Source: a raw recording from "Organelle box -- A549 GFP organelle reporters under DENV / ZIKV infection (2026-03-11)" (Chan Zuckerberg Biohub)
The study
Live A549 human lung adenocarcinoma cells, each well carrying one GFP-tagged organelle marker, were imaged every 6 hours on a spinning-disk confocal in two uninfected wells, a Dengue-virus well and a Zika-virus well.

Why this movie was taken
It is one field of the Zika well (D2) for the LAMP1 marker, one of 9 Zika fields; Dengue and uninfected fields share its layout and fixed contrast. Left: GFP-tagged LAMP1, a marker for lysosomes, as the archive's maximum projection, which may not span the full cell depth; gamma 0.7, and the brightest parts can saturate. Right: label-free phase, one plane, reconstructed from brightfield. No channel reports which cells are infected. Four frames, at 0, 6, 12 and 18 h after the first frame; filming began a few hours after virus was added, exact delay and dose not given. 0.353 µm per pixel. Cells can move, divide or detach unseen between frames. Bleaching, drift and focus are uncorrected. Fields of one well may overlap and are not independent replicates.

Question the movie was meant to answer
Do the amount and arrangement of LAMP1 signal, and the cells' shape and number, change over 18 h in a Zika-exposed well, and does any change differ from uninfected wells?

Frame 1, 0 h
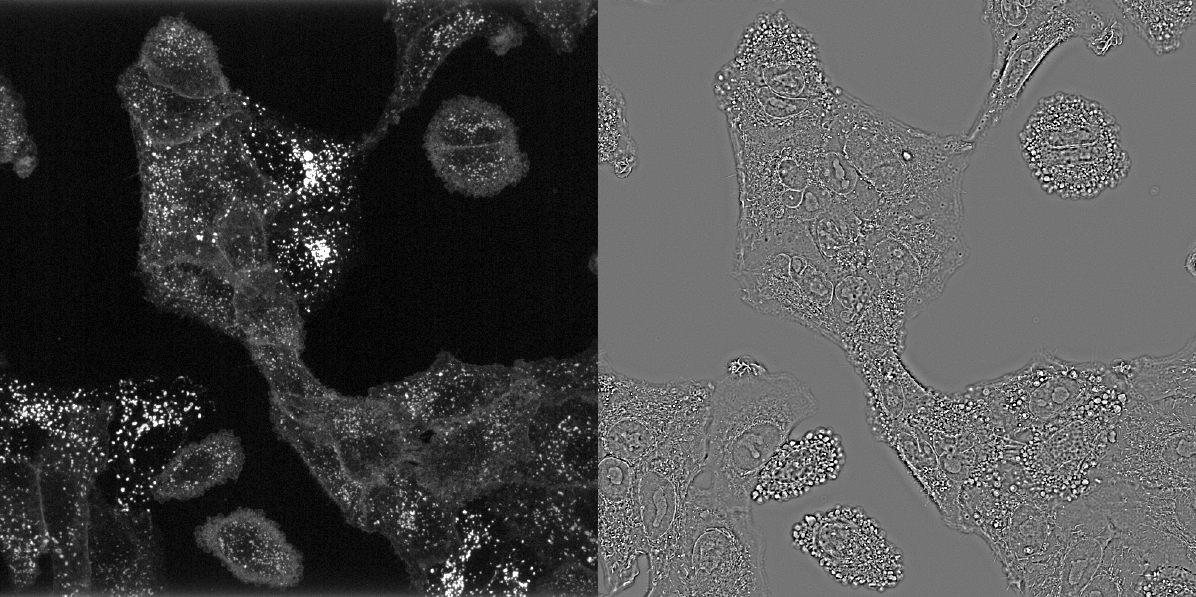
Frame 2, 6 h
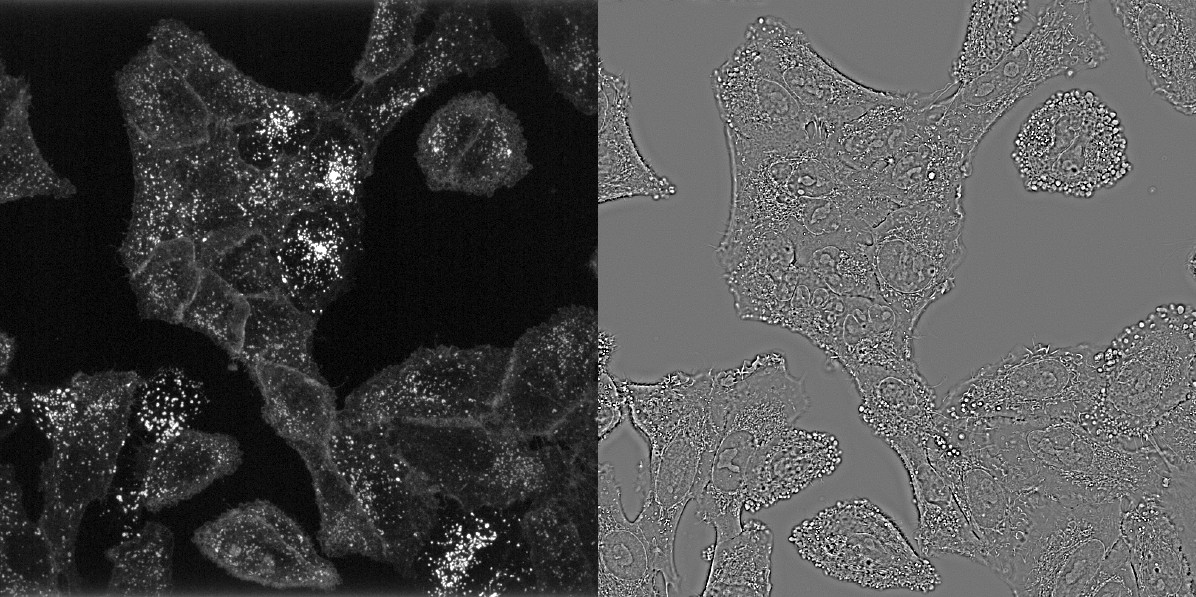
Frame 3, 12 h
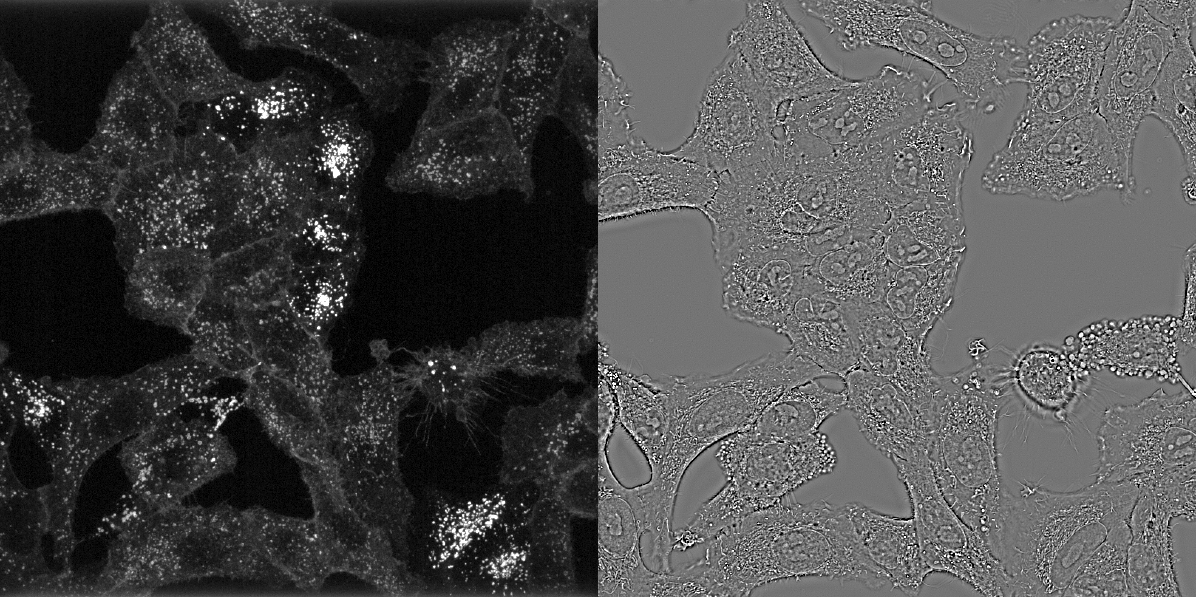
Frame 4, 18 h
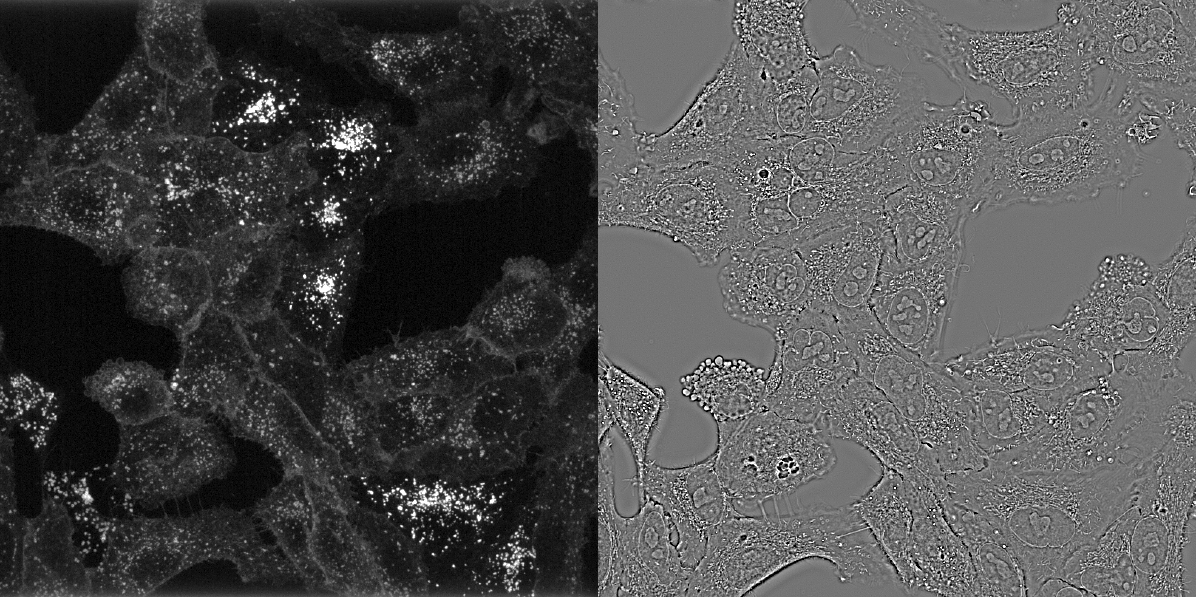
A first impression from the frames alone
Two stable LAMP1 states: bright lysosomes with dark borders versus fine lysosomes with lit borders. Seen: a few cells hold large, bright LAMP1 organelles over an unusually dark cytoplasm with almost no border signal. Their direct neighbours hold fine puncta, haze and lit borders. No cell clearly crosses from one state to the other in 18 h. Known: LAMP1 can reach lysosomes by way of the plasma membrane, and overexpression usually raises surface and lysosomal pools together. Inference: the opposite pattern suggests a difference in sorting, endocytic retrieval or lysosomal mass, or different reporter integrations, rather than expression level alone. Bright-LAMP1 cells also occur in uninfected wells, so Zika is not needed.

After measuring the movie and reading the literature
Bright-lysosome cells show little marker at their edges
In a lung-cell line carrying a glowing lysosome tag, a few cells in three of six films, one of them uninfected, keep the tag in large bright lysosomes and show little of it at their outer edge, and in three apparent divisions both daughters kept the pattern.

The tests that would settle the cause cannot be run on these movies: there is no surface LAMP1 stain, second lysosome marker, autofluorescence channel or construct record. What follows concerns a pattern, not a mechanism.

Most cells in this LAMP1-GFP line show fine lysosomes, a haze and lit borders. A few hold large bright lysosomes in a dark body with dark edges. Bright-cell puncta are at least 2.4 times those of dim cells (102 against 42). In a blind test that outlined cells from phase, 31 of 32 edge segments beside bright lysosomes in the main movie were darker than the median dim edge (10 against 36). An uninfected field gave 4 of 5, and the Dengue field only 2 segments. These segments come from few cells, and some dim cells have edges as dark.

Thin, flat cells would look dark at the edge anyway. One mitotic bright cell in an uninfected well argues against thinness alone: its retraction fibres, clear in phase, are near background in GFP, while a rounded dim cell's fibres are lit (90th percentile 9 against 54). This is one cell against one, in different wells.

The maximum projection may not span the full depth, so a missing top surface could darken a rounded cell. It does not easily explain unlit fibres near the glass, or touching cells that differ in one frame. Saturation understates puncta. Six-hour sampling means daughters are identified by position only. No averaging was applied, but the frames are reduced in size.

In 3 of 3 apparent divisions both daughters were bright-dark. The cells occur in 3 of 6 fields, one uninfected, and are essentially absent from another field of the same Zika well, so infection is not needed.

Evidence against two strict states: mixture models did not discriminate; nuclear haze overlaps, with 3 of 20 bright measurements above the dim upper quartile; one cell combined large bright lysosomes with lit ruffles, its puncta fading by 18 h. 'A minority with at least one intermediate' fits better.

The likeliest cause is ordinary: a mixed reporter line. Reporter-poor cells with autofluorescent granules are a serious rival. A real retrieval difference remains possible, since surface and lysosomal LAMP1 can shift in opposite directions (PMC13193097), but is untested.

The record has no paper, and no paper found describes this mosaic, including an A549 LAMP1-NeonGreen study in the passages read (PMC8198894). The practical value is a caution: whole-field LAMP1 brightness may depend on how many such cells a field holds, which could be mistaken for a viral effect.

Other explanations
1. Reporter-poor cells with autofluorescent granules (lipofuscin, lamellar-type bodies). About 25 %. For: dark edges follow with no sorting change; the DENV_0 cell is very large with at least two nuclei visible. Against: puncta at least 2.4 times the neighbours' and saturated; some such cells divide. Not excluded with one channel.

2. A real difference in LAMP1 sorting, retrieval or lysosome mass on the same reporter. About 15 %. For: surface and lysosomal pools can shift in opposite directions (PMC13193097). Against: nothing here separates it from reporter differences.

3. Thin, flat cells giving faint edges. About 10 % as full explanation, and probably a contributor. For: most bright cells are spread; some dim edges are equally dark. Against: the mitotic bright cell has a dark rim and fibres, but that is one cell compared with one.

4. Projection, focus, saturation or infection artefact. About 5 %. See full report.

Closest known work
Nearest: PMC13193097 (opened, passages). Most newly made LAMP1 reaches lysosomes via the plasma membrane and AP-2 endocytosis; Arl8b loss raises surface LAMP1 and impairs lysosomal delivery. Same: the two pools can shift in opposite directions. Differs: knockdowns; surface differences between lines, not a mosaic of touching cells.

PMC8198894 (opened, passages): stable A549 LAMP1-NeonGreen line, no strong overexpression by blot. Same cell type and marker; the passages returned do not describe border-versus-lysosome heterogeneity.

PMC12419843 (opened, passages): surface LAMP1 marks senescent cells. Differs: here large bright cells have less edge signal and some divide.

PMC3931630 (opened, passages): tags on lysosomal proteins can be cleaved or mis-trafficked. Differs: mCherry, mainly luminal proteins, no mosaic.

Left as new: only the within-line mosaic and its apparent persistence through three divisions.

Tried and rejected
Tile mixture modelling as a test of two populations: prefers several components even in fields without bright-dark cells, and gaps inside the mask mimic high ratios.

First hand-chosen free-edge profile (0 h: dim 84-166, bright 5-13 just inside): exaggerated the contrast, because the dim side chosen was unusually bright. Replaced by the blind segment test.

Wide fibre sectors: contaminated by lit neighbours, replaced.

Intermediate cell first measured with a misplaced centre at 18 h (47), re-centred to 77.

Searches on inherited lysosome heterogeneity, A549 lamellar bodies, surface LAMP1 and expression, tag cleavage and reporter lines: no description of this mosaic in the titles, openings and passages returned.

